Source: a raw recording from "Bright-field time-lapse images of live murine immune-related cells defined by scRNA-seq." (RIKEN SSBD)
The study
The depositors filmed single live mouse cells in bright field, then isolated them with an automated cell picker and profiled them by single-cell RNA sequencing, which gave each cell its type. One set covers three cell lines (T cell, leukemia, hematopoietic progenitor); another covers primary blood CD4+ T, CD8+ T and B cells.

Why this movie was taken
It is one of many recordings in a collection pairing label-free images with sequencing-defined cell types, and was not chosen for a particular event. It shows one cell typed as the leukemia line, from the three-line set, apparently imaged as a mixture (inferred from the file name). Greyscale transmitted light, Nikon Ti2-E inverted microscope, 20x objective, one focal plane; there is no reporter, and brightness depends on optical contrast and focus. 30 frames, 1 min apart, 0 to 29 min. The field is 32 x 32 µm, enlarged 4x to 0.08 µm per pixel, with fixed contrast. The crop appears re-centred on the cell in each frame (inferred), so travel across the dish cannot be read. No treatment or stimulus is recorded; medium, temperature and substrate are unknown.

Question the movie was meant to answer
What do the outline, surface and internal texture of this cell look like in bright field, and do they change over 29 min?

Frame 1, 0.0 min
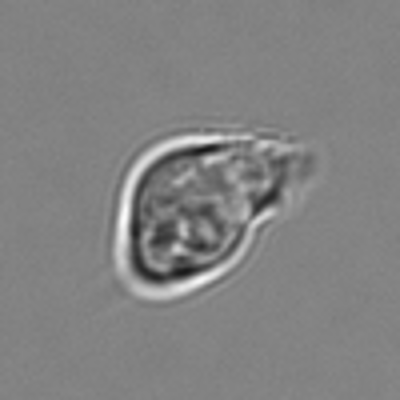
This is a single mouse leukemia-line cell, a blood-derived cell that grows without a tissue around it. Under its membrane lies a cortex of actin and myosin whose tension rounds the cell up; where actin instead polymerises against the membrane, the cell pushes out thin sheets or blunt lobes. In other leukocytes, the balance between these two sets front and rear and drives crawling. Nothing is labelled, so contrast comes from refractive index and focus. The recording asks how much shape and internal texture alone reveal of a cell later typed by its RNA, and whether they change in half an hour without a recorded stimulus.

The cell is already polarised. Its broad body, about 11 µm across, keeps a smooth, steep edge, as expected of a tense cortex, while the opposite end narrows past a slight neck into a thin, irregular, low-contrast protrusion, probably an actin-rich ruffle or lamella. A very faint line leaves the rounded end and could be a retraction fibre, which would make that end the rear, but one frame cannot show direction. The interior is coarsely mottled, presumably nucleus, organelles and vesicles that cannot be told apart here. The continuous outline and lack of blebs on the body suggest an intact, living cell.

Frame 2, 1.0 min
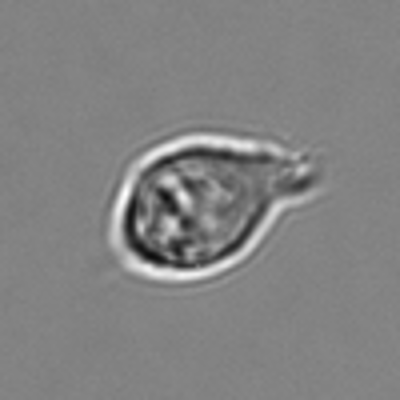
The cell keeps its polarity but remodels quickly, and it advances: measured against the still background texture, it moves about 5 µm in this minute toward its narrow, ragged end, which is therefore the front. The body tightens into a teardrop, and the shoulder beside the neck becomes a smooth taper running into a narrow tip. Actomyosin contraction in the cortex would pull the body in like this, while actin turnover rebuilds the tip. The ragged, faint protrusion is now a more compact knob with sharper edges, so it has probably partly folded or thickened, though a tilt or small focus change could add to this.

The contents rearrange too. Coarse, high-contrast inclusions now lie mostly in the half toward the rounded end, leaving smoother cytoplasm near the neck. Contraction-driven flow or rolling of the nucleus could do this, but single granules cannot be followed across a one-minute gap. The faint line is still just visible at the rounded end, which now trails, so a retraction fibre is its likeliest identity.

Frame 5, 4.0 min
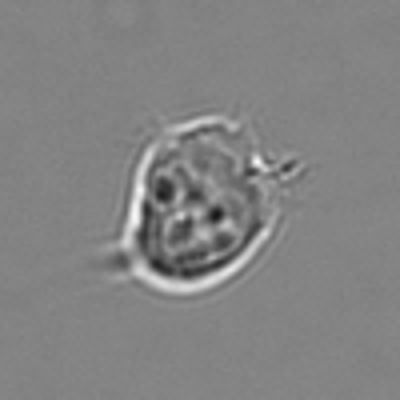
The cell crawls forward and rebuilds its protrusive end almost every minute. Between 1 and 4 min it covers about 11 µm of dish, away from its rounded end, slowing in the last minute. The knob gives way to a smooth, blunt lobe by 2 min, a small ragged ruffle appears on a more oval body at 3 min, and by 4 min that half has spread into a broad, uneven margin with a side ruffle. The edge there has lost contrast, as expected if the cytoplasm thins into an actin-driven lamella, although focus could contribute.

The opposite end stays mostly rounded, apart from a brief thin crescent of membrane at 2 min. It then draws out faint fibres and, by 4 min, a short stub with streaks. Because the body has moved away from them, these fit retraction fibres at a contractile, still-tethered rear. Passive drift could also carry a loosely attached cell, but travel toward the ruffling end favours crawling.

Rounded dark inclusions, 1–2 µm across, remain mainly in the rear half; they could be vesicles, or nucleoli within an unresolved nucleus.

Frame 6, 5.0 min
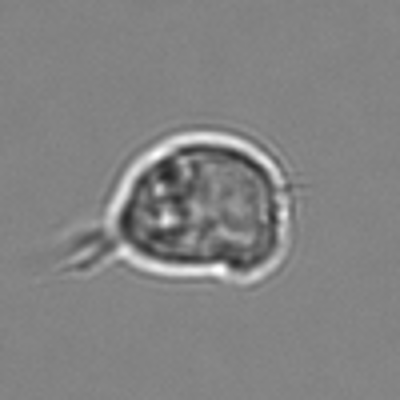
The cell draws in its ruffled margin, reverses briefly and reorganises around its tail. The body shifts about 3 µm back toward the tail side, its first backward step. The spread edge and side ruffle of 4 min are gone, leaving a blunt front with a finely uneven edge and a few tiny spikes. The body is now a compact dome, about 14 by 11 µm, with its long axis turned toward the tail. Cortical actomyosin tension has probably pulled the thin margin back into a steep edge, although a focus shift could also sharpen it.

The stub has grown into a split, streaky tail roughly 6 µm long, nearly twice its earlier length. The body did not pull away from it, so stretching by forward movement cannot explain the growth. Membrane and cytoplasm flowing back onto the tethering strand would fit, as would a new protrusion at that end.

The contents are segregated along the same axis: coarse granules crowd the tail half, while the front half is finely textured. That smoother region could be the nucleus or organelle-poor cytoplasm. A notch low on the front flank may mark a fold or the base of a new lobe.

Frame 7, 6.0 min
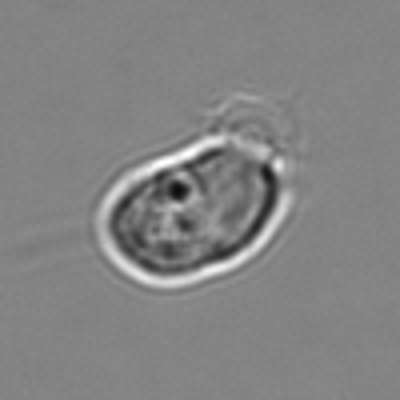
The cell resumes crawling: it moves about 7 µm away from the tail side, resolves its tail and puts out a new protrusion at the opposite end within a minute. A thin, scalloped sheet, about 6 µm wide and 4 µm long, extends from one corner of the front, where the steep body edge is interrupted. Its faint, uneven outline fits an actin-driven lamella or ruffle better than a smooth, pressure-driven bleb. The notch on the front flank has smoothed out, so it was probably a transient fold, not the base of this sheet.

The split tail stub is gone and the rear is rounded, probably because cortical contraction drew its membrane in as the body advanced. Faint streaks remain behind, reaching farther from the body than before, as expected of retraction fibres or a thin membrane tether drawn out by the advance.

The body is now a longer oval with slight inward bends along both flanks. Granules stay rearward, including a sharply dark inclusion about 1.5 µm across, perhaps a vesicle or lipid droplet; its contrast may reflect focus.

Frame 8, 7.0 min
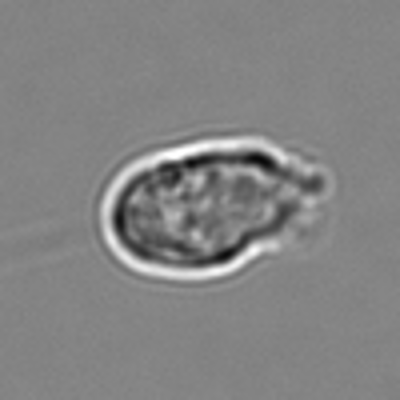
The cell crawls another 9 µm or so, its fastest minute so far, while replacing its sheet with a new protrusion and steering its front toward it. Rear and front edges advance by similar amounts, so the whole body travels rather than merely stretching. The scalloped lamella of 6 min is gone from its corner, and the front now tapers into a ragged tip extending about 3–4 µm: a short, dense finger with a rounded end beside a faint, thin patch. Actin has probably disassembled at the old site and polymerised at the new one, although the old sheet may have swung round or folded into the finger. One flank has drawn inward into a shoulder behind the tip, as local cortical contraction would do, and the body's long axis has turned to match.

The rear stays smooth and rounded. Its faint streaks lie on the same line on the dish as a minute earlier and follow the cell's track, which favours retraction fibres or a trailing tether over passing debris.

The sharply dark inclusion has faded to a weaker patch near the same flank, so its earlier contrast probably depended partly on focus. Mottling now reaches farther forward, through mixing or a shifted focal plane.

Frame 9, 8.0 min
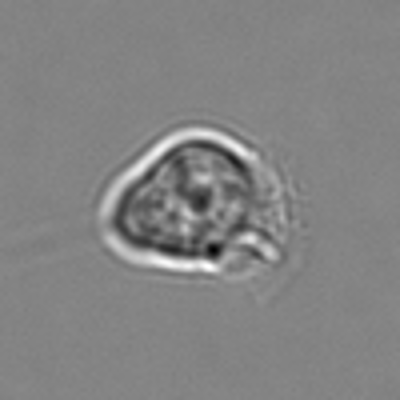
The cell stops crawling, swaps its narrow tip for a broad front and shortens its body. The rear edge stays where it was on the dish while the body's front edge draws back about 2–3 µm, so the shortening comes from the front. The dense finger of 7 min is gone, and a thin, finely textured margin about 7 µm wide and 2–3 µm deep now fans out across the front, its faint outer edge fitting an actin-driven lamella. It has widened sideways but reaches no farther forward than the finger did. At one corner a curved ridge, probably a membrane fold or ruffle, borders a small, smooth, faint lobe about 2–3 µm across. That lobe could be a bleb or the rounded edge of a thin sheet, and one frame cannot separate them.

The body has become a rounded triangle, bulging on one flank while the rear narrows behind a slight inward bend. Cortical contraction could redistribute the contents like this, though the cell may also have rolled. The rear streaks persist but are weaker.

A dark inclusion about 2 µm across now lies centrally, and a smaller, sharper one sits at the base of the lobe. Whether they moved there or came into focus is unclear.

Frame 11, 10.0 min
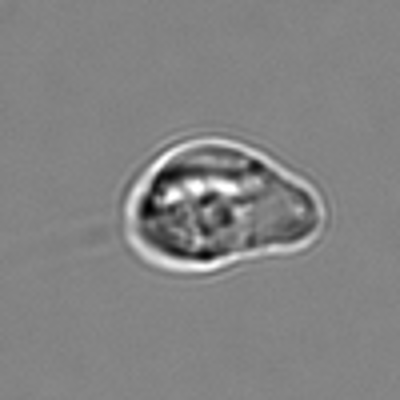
The cell withdraws its thin front, then builds a thick lobe in its place. By 9 min the textured margin, ridge and small lobe of 8 min are gone, and the broad body tapers to a spike about 3 µm long. Contraction probably gathered the sheet into this spike, perhaps as a folded remnant. A minute later a blunt lobe about 6 µm long and wide fills the same end, and the whole cell is about 16 µm long.

The lobe's smooth, steep edge and even, granule-poor cytoplasm suggest that cortical pressure pushed fluid cytoplasm forward, unlike the earlier ragged ruffles. An actin-filled pseudopod could look similar, and the minute of growth was not sampled.

Coarse contents stay in the rear body, where a new high-contrast band about 6 µm long follows one flank. It may be a surface fold or the edge of the nucleus, enhanced by focus. A dark central inclusion appears in all three frames, possibly the same nucleolus or vesicle. The persistent rear streaks keep the same polarity.

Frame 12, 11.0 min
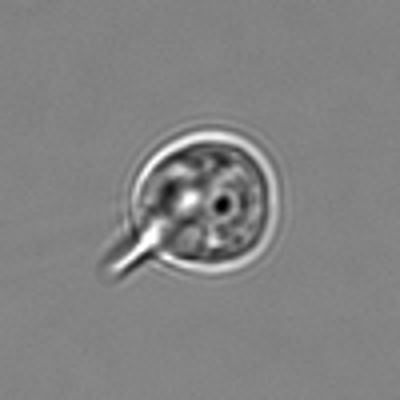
The cell loses its front lobe, rounds up and backs off about 4 µm toward the streaks, so cortical tension now dominates over protrusion. The blunt lobe of 10 min is gone, and the front edge has receded about 5 µm while the opposite edge has moved about 3 µm the other way: the whole body has shifted, not just shortened. It is a nearly circular dome about 11 µm across with a smooth, steep edge. Its outlined area has shrunk, so it has probably grown taller; volume cannot be read from one focal plane. A pull along a tether at the streaks could drag a weakly attached round cell like this, as could crawling or drift.

On the streak side, a stiff-looking rod about 1 µm wide extends some 3–4 µm from the body, and its base appears to overlap the cell. Its tip reaches ground the body had not covered a minute before, so it was not simply left behind by the retreat; a taut tail or a new protrusion fits better. The faint streaks persist on their old line, at a different angle from the rod, so the two may be separate.

The long flank band has gone, which favours a transient fold or focus effect. A round inclusion about 1.3 µm across is now very dark and ringed, probably a vesicle or droplet whose contrast depends on focus.

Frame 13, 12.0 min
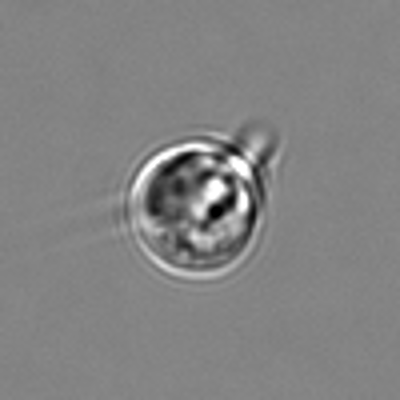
The cell stays rounded under cortical tension and nearly in place on the dish, but its one projection changes sides. The rod of 11 min is gone, and a blurred, blunt knob about 3 µm across now stands at roughly the opposite pole. Retraction of the rod and growth of a new lobe within the minute would explain this. The cell may instead have rolled, carrying one projection around; a weakly attached sphere could do so, and the rod's base did overlap the body. The knob's soft outline suggests it lies outside the focal plane, so a bleb and an actin-filled pseudopod cannot be separated. High-contrast arcs beneath its base may be folded membrane or cortex.

The faint streaks hold the same line on the dish, away from where the rod stood. The strand has therefore outlasted the rod, and a full roll is harder to reconcile with it if it is attached to the cell.

A very dark inclusion persists near the centre beside a bright patch, while the surrounding texture has rearranged, which fits rolling or internal flow.

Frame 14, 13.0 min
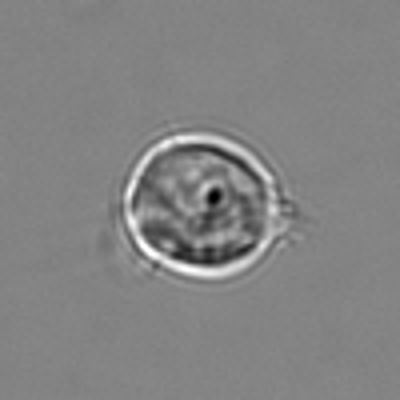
The cell takes back its knob and slides about 4 µm farther toward the streaks, while cortical tension keeps most of the body smooth. The blunt knob of 12 min is gone from its shoulder, and a patch of edge about 5 µm wide, roughly an eighth of a turn away, now tapers into several faint spikes 2–3 µm long. The spikes stand on the side the cell is leaving, and their tips lie within ground the body covered a minute earlier. Short tethers or wrinkled membrane left by the retreating edge are therefore at least as likely as new actin-bundle spikes or the rim of a ruffle. The body has gone from a circle to a slightly pointed dome about 12 µm across.

The streaks are weaker, with a faint smear and a small dark speck nearby, but a trace remains on the same line, so defocus is likelier than detachment. The dark inclusion, about 1.3 µm across, stays near the centre, but its bright neighbour and the arcs under the knob are gone. The whole interior looks flatter and the outline sharper, so a focus change probably contributes. The inclusion's nearly unchanged position argues against a large roll, if it is the same object.

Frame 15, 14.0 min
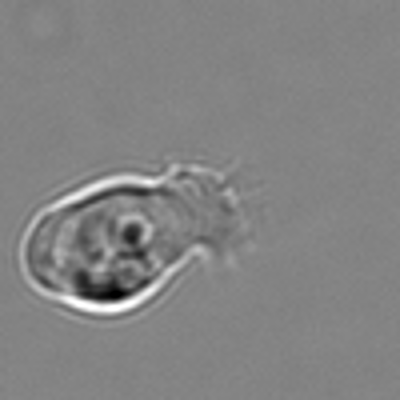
The cell stretches out of its rounded state as the body moves about 3 µm toward the streaks while the far margin stays put. Between them lies a thin, ruffled sheet about 6 µm deep and 8 µm wide, with a folded rim and fine spikes. Its outer edge stands about where the spikes ended at 13 min, so the sheet has not advanced over the dish: it occupies ground the body has just left. An adherent, actin-rich margin held in place while the body is pulled back would look like this, though part of the sheet may have spread anew within the minute.

The body lengthens and narrows to about 9–10 µm as the whole cell reaches roughly 18 µm. At the streak-side end, which leads this movement, a smooth, paler cap about 3 µm deep bulges behind slight shoulders, probably where cortical contraction squeezes cytoplasm toward it; a bleb or forming uropod could look alike.

Coarse contents stay in the body and out of the sheet. A ringed inclusion persists, and a very dark crescent lines one flank, perhaps packed organelles or a focus effect.

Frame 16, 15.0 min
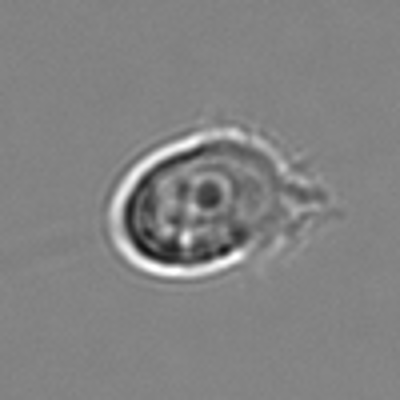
The cell relaxes its stretched shape, drawing in the streak-side end by about 1 µm and narrowing the other. The body shortens and thickens into an egg about 13 µm long, and the broad sheet of 14 min narrows to a ragged point about 4 µm long, whose tip stays about where the sheet's edge was. A steep edge now runs where one side of the sheet had been, so cytoplasm has probably filled its base as the rear was pulled in by cortical tension. The pale rear cap has merged into the rounded contour. Ridges and oblique streaks at the tip suggest the remaining sheet has folded, with a few spikes left as actin disassembles, though renewed ruffling could look similar.

Faint streaks trail from the rounded end, on the same line on the dish as before, supporting a fibre or tether there.

The ringed inclusion keeps its arrangement with two smaller dark patches, so it is probably the same object and the cell has not rolled much. It looks paler and larger, about 2 µm across, and the dark flank crescent has thinned to a rim; a focus change could explain both. Faint arcs around the inclusion might outline a nucleus, making it a nucleolus, but a vesicle's diffraction rings would look alike.

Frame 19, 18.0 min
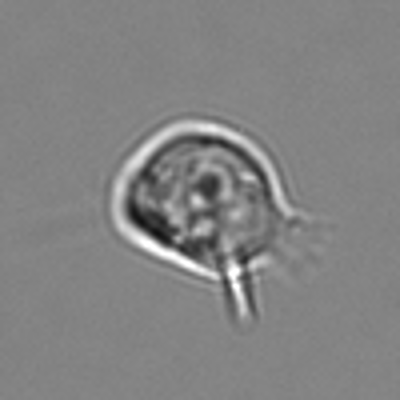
The cell runs another protrusion cycle at one end while its body drifts about 3–4 µm the other way, along the line of the streaks. By 16 min the ragged tip is replaced by a granule-poor lobe about 5 µm wide, edged by a thin ruffle, so cytoplasm has probably filled the space behind an actin-rich margin. A minute later the lobe is gone: cortical tension has rounded the body to about 12 µm, leaving a bright fold and small ruffle where the front collapsed.

By 18 min a faint fan about 4 µm deep spreads near that ruffle and reaches 2–3 µm past the previous edge, so it is a real advance of membrane, probably a lamella. Beside it stands a straight rod about 4–5 µm long with a bright core and dark sides: a ruffle seen edge-on, a rolled fold or a stiff actin-rich finger. It appeared within a minute, away from the rear streaks, so it is not a tail on that strand.

The streaks stay at the rounded end, clearest at 16–17 min. The protrusive end keeps its place but does not set the direction of travel, as if a pull on the strand outweighs traction at the front. The ringed inclusion stays central despite the reshaping, though its ring blurs at 17 min, perhaps through focus.

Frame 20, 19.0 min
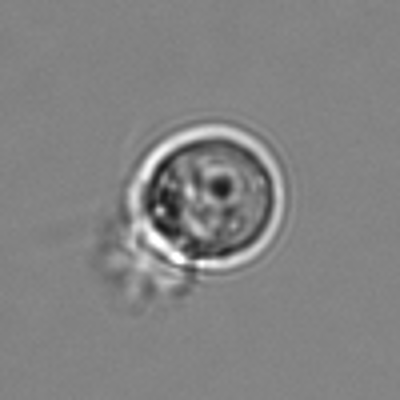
The cell collapses its front and opens a new ruffling site on its granule-rich side, the side toward which the body is slowly moving, about 2 µm in this minute. Its protrusive polarity is therefore less stable than at 15–18 min. The fan and rod are gone, and cortical tension has pulled that end into a smooth arc on a nearly circular body about 11–12 µm across. The rod therefore lasted less than two minutes, which suits a transient fold or ruffle better than a lasting tail.

A blurred, lumpy fringe about 7 µm wide and 3–4 µm deep now borders a previously smooth flank, roughly a fifth of a turn from the rod and close to the faint streaks. New actin assembly there is the likeliest cause, though the old ruffle may have swept around the edge, or retracting membrane may have crumpled. Its softness suggests it lies partly out of focus.

The ringed inclusion and flank granules keep roughly their places, arguing against a large roll. The inclusion is darker and crisper, probably through focus.

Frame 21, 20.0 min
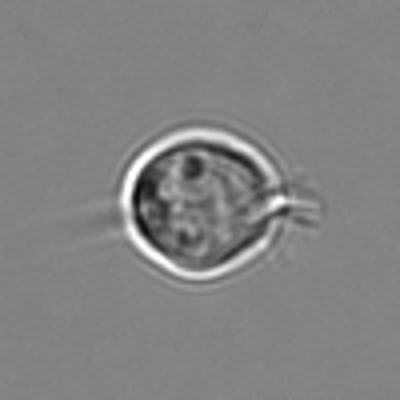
The cell abandons the ruffle on its granule-rich side, keeps sliding slowly toward the streaks, by about 2 µm, and shows a narrow projection well over a third of a turn away, on the side it is leaving. The soft fringe is gone, and cortical tension has left a smooth, steep edge there, so the site at 19 min was a brief detour. The projection reaches about 3 µm out in thin strands, and its bright ridge with a dark side continues about 3 µm across the body. Its tip stands about where the body's edge was a minute ago, so it may be membrane that stayed attached and folded as the body withdrew, rather than fresh growth. An actin-rich ruffle running onto the upper surface would look much the same. The old fringe sweeping around within the minute is also possible.

The flanks flatten toward the projection. The dark inclusion, if the same one, has moved about 3 µm toward one flank and lost its ring, so the cell may have partly rolled or its contents flowed. Dark granules remain on the streak side, and the streaks persist on their old line.

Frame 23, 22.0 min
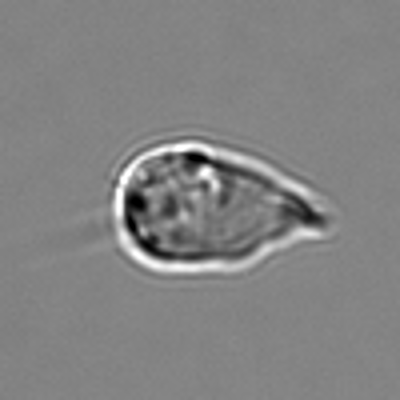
The cell ends its backward slide and turns round, building its narrow projection into a tapered front. By 21 min the base widens into a cone, with the ridge still running several micrometres back over the body and a faint thin sheet beside the tip; the tip itself has not advanced. By 22 min the ridge and sheet are gone, smooth, steep-edged cytoplasm fills the cone behind a dense tip, and both the body and the tip have moved about 2 µm forward. The attached fold probably served as an anchor into which cortical squeezing of the body, now about 10 µm wide instead of 12, pushed cytoplasm, with actin growth at the tip following. Traction on an adherent tip would stretch and pull the cell similarly.

The contents separate sharply: granules pack the streak-side half, while the front half is finely textured and might hold the nucleus or organelle-poor cytoplasm. A slight shoulder and a bright curved feature mark their boundary on one flank. The dark inclusion keeps its flank position at 21 min, arguing against continued rolling, but at 22 min cannot be distinguished securely from a dark patch there. The rear streaks persist.

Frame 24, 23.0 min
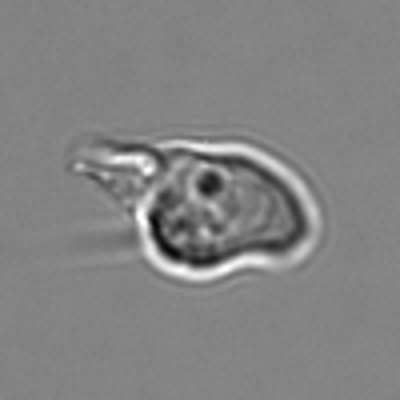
The cell crawls forward about 5 µm, away from the streaks, so its tapered front did win traction. The dense tip has vanished into a broad, smooth, blunt lobe. Cytoplasm probably filled the cone and overtook the tip, and an inward bend on one flank marks the lobe's base.

At the granule-rich end, a thin, textured sheet about 6–7 µm long has appeared beside the faint streaks. A bright ridge with a dark side borders it and meets the body at a notch, much like the folds at 18 and 20 min. The sheet lies on ground the body covered a minute ago, so membrane pulled out behind the advancing rear fits at least as well as a new actin-driven ruffle; one frame cannot separate them. The streaks have shifted about 1 µm sideways with the body and changed angle, which argues that they are a strand joined to the cell rather than a mark on the dish.

Granules stay on the streak side, now the trailing side. A ringed inclusion about 2 µm across is sharp again, possibly the earlier one returning to focus.

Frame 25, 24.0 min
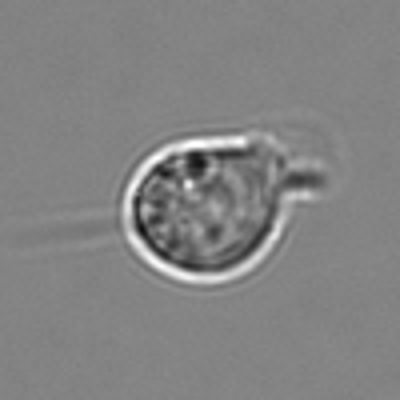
The cell advances about another 4 µm and gathers itself into a rounder body with one active end, opposite the streaks. The body, about 13 by 12 µm, has moved into and past the ground held by the blunt front lobe of 23 min, so the lobe was overtaken by the body rather than pulled back. The folded sheet at the granule-rich end has gone, leaving a smooth, steep edge, as rear retraction under cortical tension would do. The sheet lasted less than two minutes.

Ahead of the old lobe's edge, a blurred rod extends about 3–4 µm beside a small, thin patch of margin. It has a dark core and bright sides, the reverse of the 18 min rod, so it probably lies at a different height. Its tip reaches about 5 µm beyond the lobe's earlier edge, which makes a folded remnant unlikely and favours a newly extended, probably actin-rich finger or ruffle. A very faint arc beyond it could be a thin lamella or defocus.

The streaks now extend at least 8 µm and outlast the sheet, which favours a strand separate from it. Granules stay streak-side, and the dark inclusion, if the same, has shifted about 2 µm toward the flank.

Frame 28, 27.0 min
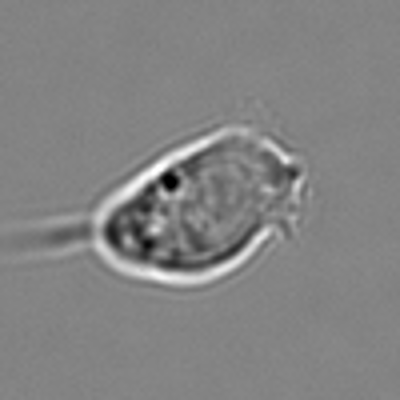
The cell keeps a broad ruffling front opposite a narrowing rear for three successive minutes, but this steadier polarity no longer carries it forward. It barely advances by 25 min, slips back about 4 µm toward the streaks at 26 min, and then stretches forward again by about 2 µm. The rod of 24 min gives way by 25 min to a wide, ragged margin with curled strands, probably fresh actin ruffles. Cytoplasm fills in behind it, leaving a blunt front with a small knob at one corner at 26 min, then a short fringe with fine spikes and a dense spot. The body lengthens to about 17 µm as its rear becomes a cone, as pull on a tether would produce, with rear contraction an alternative.

The streaks strengthen where they meet this cone. Their paired bright edges and dark core suggest that the several fibres I described may be one defocused strand or tail, and the backward slip suggests it may bear tension.

Granules crowd into the cone, while a smooth, rounded region with faint arcs fills the middle and front, possibly the nucleus. The very dark inclusion, about 1.5 µm across, keeps its place along one flank, so the cell has probably not rolled much.

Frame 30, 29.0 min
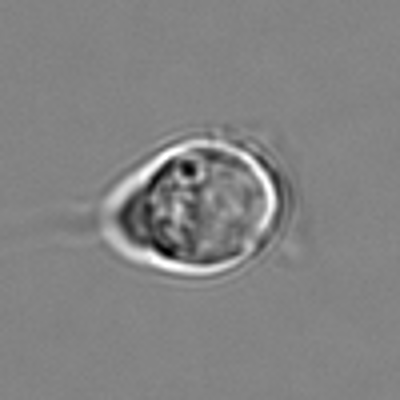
The cell comes to rest on the dish, ends its ruffling phase and shifts its shape change to the rear, so the broad front was only a longer bout. It moves no more than about 1 µm in these two minutes. By 28 min cortical tension has rounded the body to about 13 µm, leaving a shallow front crescent with a folded corner and small spikes. By 29 min the front is a smooth, steep arc with only faint wisps outside.

The streak-side end now bears a smooth, granule-poor cap about 3 µm deep, behind shoulders and a dark arc. Cortical pressure may have pushed cytoplasm past a weakened cortex as a bleb, much like the 14 min cap. A contracting uropod is also possible, and its soft edge suggests a different focal height. Granules now form a band in front of it, while the streaks have weakened, through focus or loosening.

The dark inclusion keeps its flank position, arguing against a large roll. Over 29 min, outline and surface changed nearly every minute, granules mostly stayed streak-side, and the cell went out, back and partly out again, ending about 20 µm from where it began.

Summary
This leukemia cell holds its shape through a contest between cortical actomyosin tension, which rounds the body, and protrusion, probably driven by actin, which pushes out sheets, spikes and lobes. It also travels: the background texture stays fixed while the crop follows the cell. Led by its ragged end, it crawled about 30 µm in the first 7 min, by up to 9 µm in a minute, with a short backward step at 5 min. It stalled at 8–10 min, rounded at 11–13 min and slid about 18 µm back along a faint strand by 21 min. Most ruffles in that time still formed at the end it was leaving, and the sheet at 14 min and projection at 20 min lay on ground the body had just left. It then advanced about 12 µm by 25 min, slipped back about 4 µm at 26 min despite a broad front, and came to rest by 29 min as a clear cap bulged at the strand side. So protrusion alone did not set direction. The molecular forces, and any pull by the strand, are inferred, not labelled.

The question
The movie answers this well for one cell. Outline and surface are clear: a smooth, steep-edged body about 11–13 µm across when rounded, up to about 18 µm long when extended, with one usually active end. They change almost every minute, as the ragged front at 0 min, dense finger at 7 min, rounded body at 13 min, ridged projection at 20 min and rear cap at 29 min show. The interior is coarsely mottled, with granules often crowding the strand-side half and one or more dark inclusions. Its texture changes too, but focus, rolling and real rearrangement cannot be fully separated in one plane. This activity does not typify the line: another leukemia-line recording in the set stays nearly round and within about 1 µm of its place for 29 min, and a third carries a lasting knobbed stalk.

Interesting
1. The backward slide follows the strand. From 6 to 22 min the strand keeps one line on the dish, to within about 0.2 µm, and the return path runs parallel to it. A tense membrane tether or retraction fibre may reel the cell in; neutrophil tethers reach about 20 µm and can retract (PMC8230032). The cell may instead prefer its own footprint, as epithelial cells on narrow tracks do (PMC8257581), or drift passively. I am confident of the path, not of its cause. Cutting the strand with a laser should abolish the slide only if it pulls.

2. Straight, ridged projections appear and vanish quickly (18, 20–21, 24 min) and may have different origins. The 20 min one stands where the body's edge had been, as folded membrane left behind would; the 24 min rod reaches about 5 µm over new ground, as an actin-rich finger would. Confidence is moderate. Fast three-dimensional imaging of membrane and actin, with Arp2/3 inhibition, would separate them.

3. A granule-poor cap forms at the strand-side end at 14 min, when that end leads the slide, and at 29 min, when the cell is at rest. It could be a bleb squeezed out by cortical pressure, or a uropod; confidence is low. Blebs lack actin filaments and depend on myosin contraction (PMC9337749), so filming every second with actin label and myosin inhibition would help separate them.

